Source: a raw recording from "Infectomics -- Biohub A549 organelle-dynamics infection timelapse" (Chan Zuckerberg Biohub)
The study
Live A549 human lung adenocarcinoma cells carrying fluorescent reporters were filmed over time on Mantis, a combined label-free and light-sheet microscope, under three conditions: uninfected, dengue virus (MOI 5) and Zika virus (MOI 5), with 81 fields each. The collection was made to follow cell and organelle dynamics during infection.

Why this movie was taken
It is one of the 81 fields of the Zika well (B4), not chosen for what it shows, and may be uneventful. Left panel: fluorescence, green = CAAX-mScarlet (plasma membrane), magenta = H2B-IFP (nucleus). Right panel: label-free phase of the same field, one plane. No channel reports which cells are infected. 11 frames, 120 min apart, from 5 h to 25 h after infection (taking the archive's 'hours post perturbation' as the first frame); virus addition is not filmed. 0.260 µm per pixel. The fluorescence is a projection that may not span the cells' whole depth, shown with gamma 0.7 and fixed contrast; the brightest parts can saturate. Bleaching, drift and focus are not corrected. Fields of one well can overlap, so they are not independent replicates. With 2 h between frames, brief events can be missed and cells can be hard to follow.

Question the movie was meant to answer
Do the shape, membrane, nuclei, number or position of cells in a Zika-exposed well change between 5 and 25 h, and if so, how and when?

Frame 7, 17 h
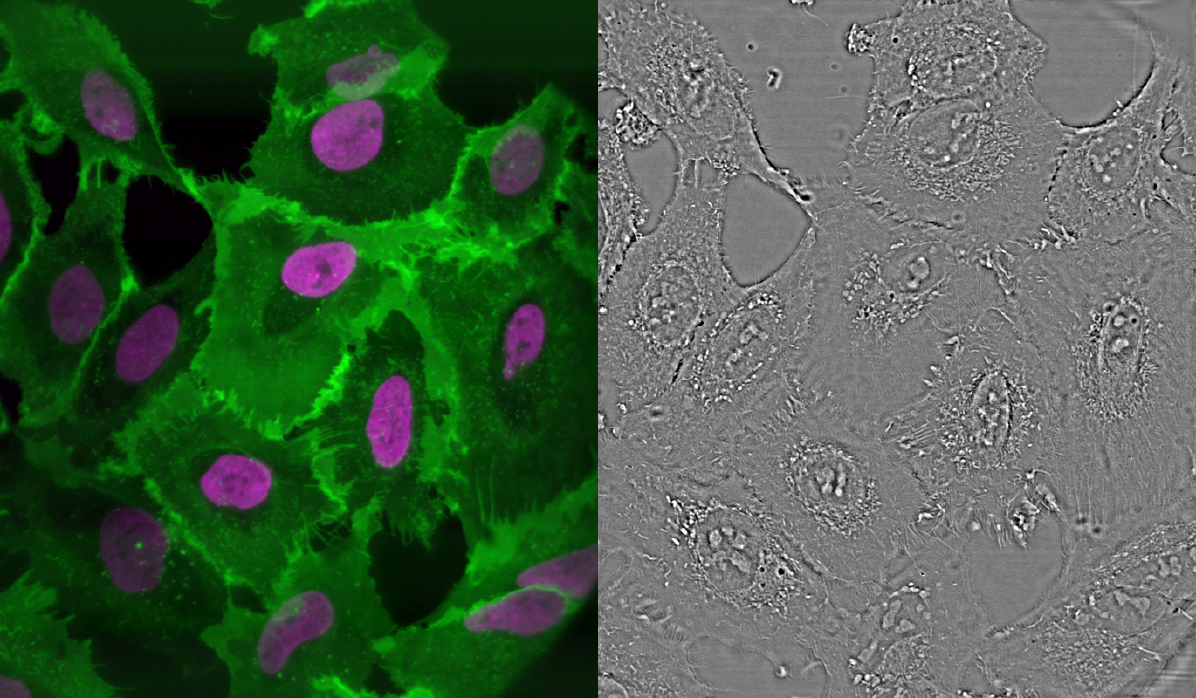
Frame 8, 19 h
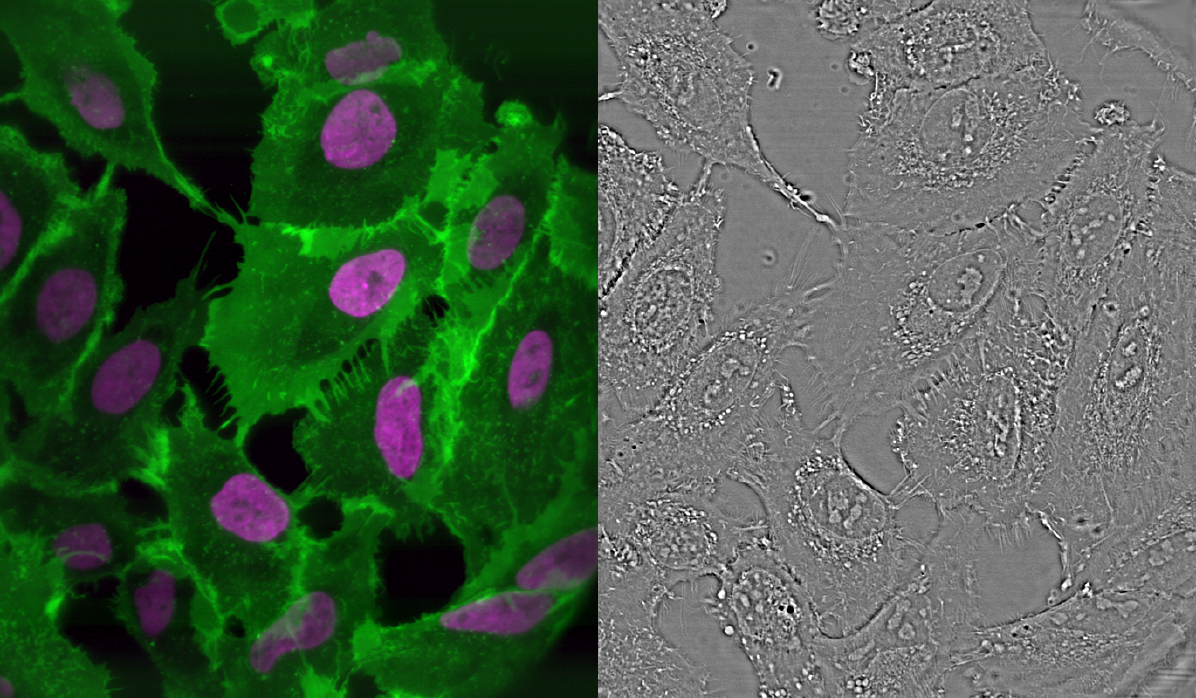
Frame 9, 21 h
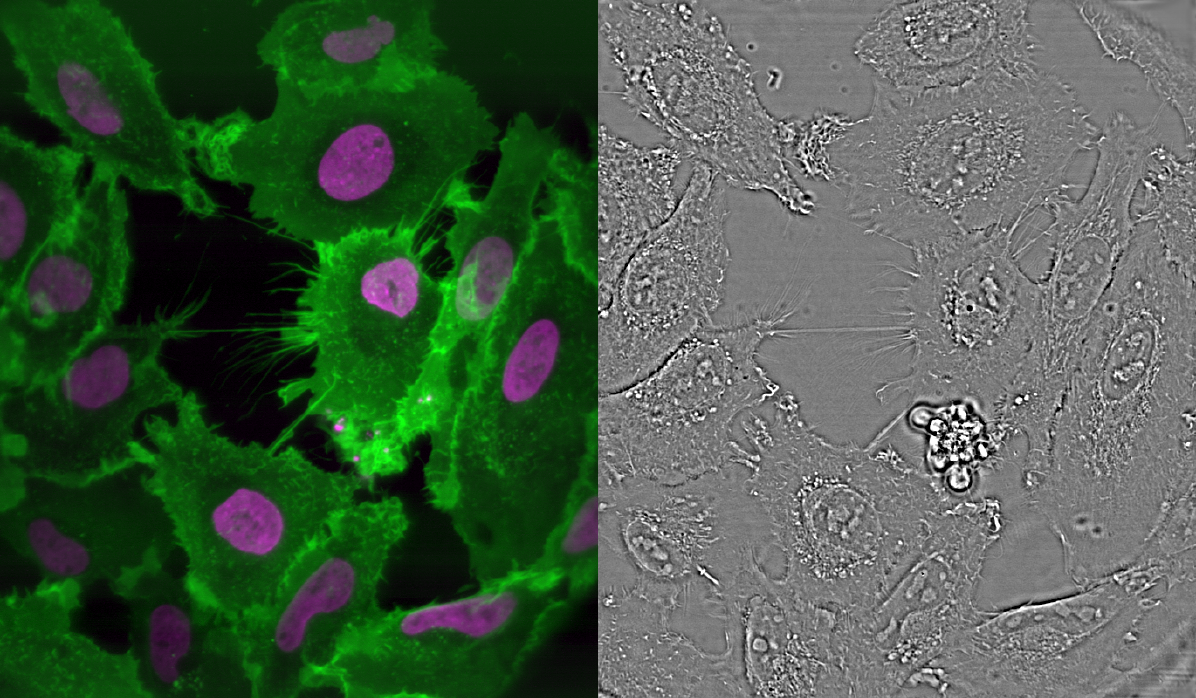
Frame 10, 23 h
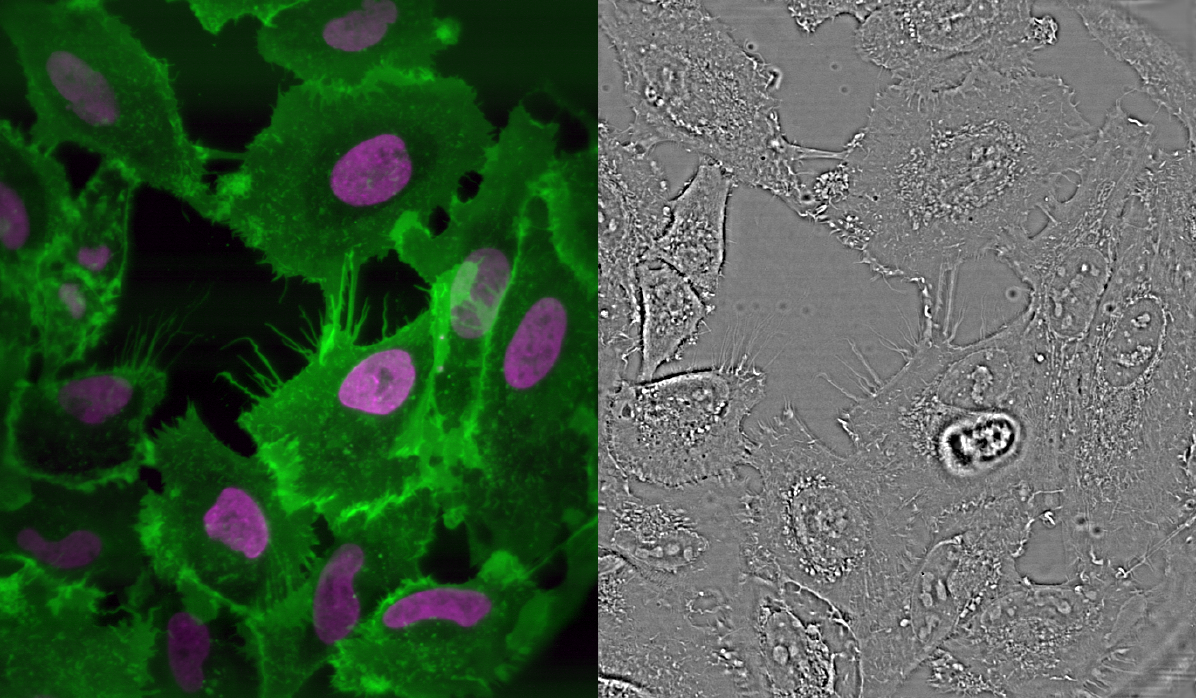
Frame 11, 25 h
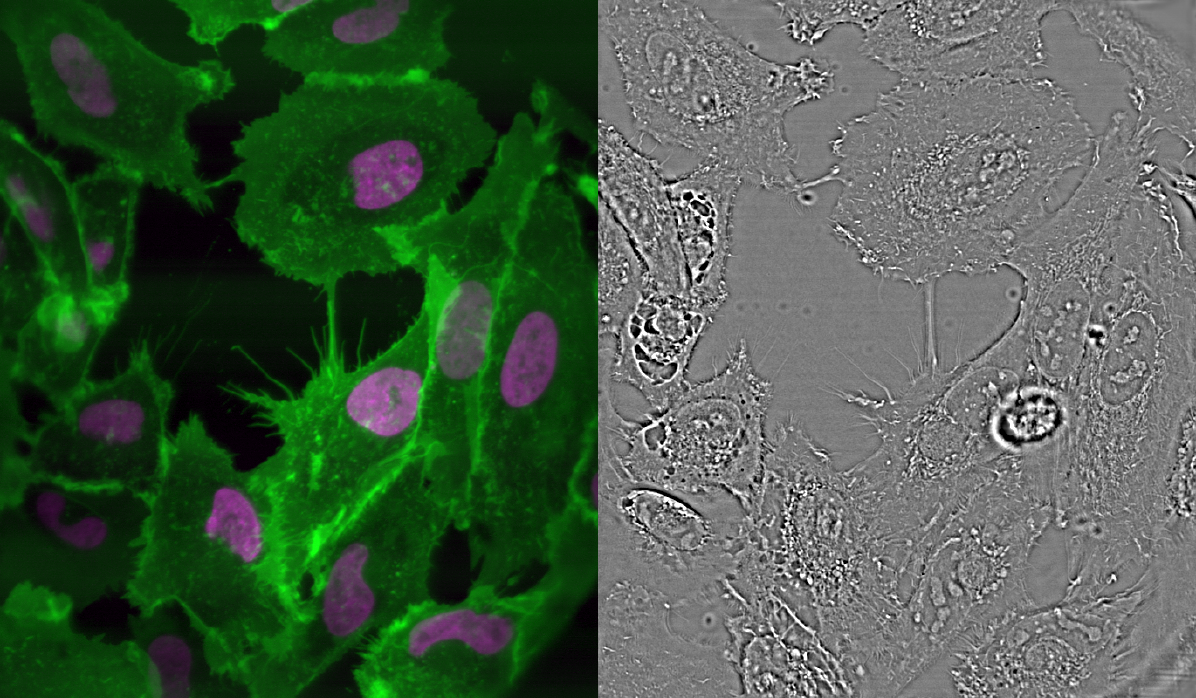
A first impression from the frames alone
Two paired cells fill with large, sharply rimmed compartments within one 2 h interval. At 23 h two compact cells sit where one interphase cell stood at 21 h. By 25 h both are packed with large phase-rimmed compartments, while their neighbours are not. Other work describes Zika-driven swelling of ER into vacuoles before a paraptosis-like death (PMC6971992), so this is a candidate for a virus-specific death route. Swollen endosomes, macropinosomes or early blebbing could look the same. The near-synchrony in a likely sister pair suggests a shared inherited state, such as a common virus load or a faulty division. No channel marks infection.

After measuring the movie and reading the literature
Two likely sister cells fill with fluid vacuoles
In a Zika-exposed dish, two cells that had apparently just divided filled with large clear compartments within two hours; similar compartments were seen in one of two other Zika fields, where one cell seemed to lose them again.

What could not be tested comes first: infection, compartment identity and depth. There is no viral or organelle marker, phase is one plane, and each condition is one well. The cause is therefore open.

What is seen is clear. Between 21 and 23 h one A549 cell at the left edge is replaced by two compact cells with a boundary between them and matched small nuclei. Division is the best reading, although mitosis falls between frames. At 23 h their cytoplasm is granular; at 25 h 2 of 2 contain rings of sharply rimmed, phase-dark compartments, up to about 10 µm². Cytoplasm continues beyond the rings, so blebs are unlikely. The cell below has one growing vacuole, so the pair is not alone.

The pair's nuclei stay small for 2 h under two thresholds. Nuclei enlarged after three control divisions and one in another Zika field, but several of those measurements are merged, at the field edge or matched only by position. The pair's H2B loss is within the range of those divisions and is no evidence of a faulty one. Falling H2B and bright membrane over the lower cell would also suit early death.

A similar ring appears in 1 of 2 other Zika fields, and in 0 of 2 uninfected and 0 of 1 dengue fields at 21-25 h. This leans towards a Zika association but is far too few to show it. One control cell has small dark droplets, and earlier control frames with raised blob counts were not inspected.

Of two vacuolated cells followed to a later frame, one apparently lost its ring between 21 and 23 h and was still attached at 25 h; the other's vacuole grew. Vacuoles leaving the plane, or a wrong match across a 2 h gap, could mimic the loss. The pair's fate is unfilmed, so the death-route reading stays open.

Processing: the vacuoles are in single-plane phase, so fluorescence projection cannot have created them, but reconstruction and focus affect their contrast and apparent size. Projection can change nuclear area and H2B, and it makes the CAAX comparison (20 of 34 blobs lower, 13 higher) uninformative about origin. The 2 h interval hides mitosis and onset.

Zika vacuolation with paraptosis-like death is known; the nearest paper opened is the review PMC6971992, and the primary paper could not be read. What remains as new is one likely sister pair after a probable division and one apparent loss of vacuoles. Organelle markers, viral antigen, z-stacks and minutes-scale imaging would decide.

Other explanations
1) Swollen endosomes or macropinosomes (about 30%). For: fluid-filled and possibly reversible; a drug causes macropinosome vacuoles in A549 (PMC9267113, abstract only). The CAAX test does not exclude it.
2) Abnormal or stressed mitosis without a viral cause (about 25%). For: likely post-mitotic pair, nuclei not enlarging. Against: in B_4_008006 the ring occurs in a cell with no division seen between 19 and 21 h.
3) Light damage, medium stress or a well effect (about 15%). Against: 0 of 2 uninfected fields at 21-25 h, but there is no vehicle control or replicate well.
4) Early death of the pair. For: small nuclei, falling H2B (111 to 91, 102 to 68), bright CAAX over the lower cell. Compatible with a death route, but no death is filmed.
5) Nuclear fragmentation instead of division (about 10%). Against: a cell boundary between two equal nuclei.
6) Blebs, focus or display artefact (about 5%). Against: cytoplasm beyond the rings, a sharp nuclear rim, and dead blebbing cells look different.
These overlap and do not sum to 100%.

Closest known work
Nearest opened: PMC6971992, a review. It says time-lapse and electron microscopy showed extensive ER-derived vacuoles in Zika-infected cells, ending in paraptosis-like death. Same: large vacuoles in a Zika context. Differs: passages read mention no sister pair, mitotic exit or loss of vacuoles. What is left as new is small: a live A549 example, its timing after a likely division (one pair), and one apparent loss of a ring.
PMC5470047 (Monel 2017, the primary paper): tried, not in the open collection, not read; it may contain reversal or sister data.
PMC9555206 (opened): Zika vacuoles in neural progenitors by electron microscopy; cites Monel for HeLa, fibroblasts and astrocytes.
PMC7508361 (opened): vacuolation in Zika-infected myoblasts at 48 h by electron microscopy.
PMC11581322 (abstract only): transient vacuolation after BK polyomavirus entry; different virus and cell.
PMC9267113 (abstract only): drug-induced macropinosome vacuoles in A549.

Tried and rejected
CAAX lining as a test of origin: of 34 dark blobs, CAAX at the edge was below the surrounding ring in 20, equal in 1 and above in 13. It compares a projection with a single phase plane, so it is uninformative; my first report leaned on it too much.
H2B sum as a sign of abnormal division: the pair sums to 57% of the earlier nucleus, but the other divisions give 72, 35, 59 and 68%, so 57% is not unusual. My earlier '68-72%' was incomplete. The undivided lower neighbour also lost signal, 460 to 311.
Neighbour's nuclear shrinkage: 210 to 160 to 148 µm², but 192 to 123 to 130 with another threshold; the last step is not robust.
Dark-blob count as a rate: rejected. Dead cells and edges dominate; control B_2_004008 reached 14 at 9 h and 24 at 17 h, frames I did not inspect by eye.
Division before vacuolation in B_4_008006: not established. Synchrony from shared inheritance: not testable with one pair.

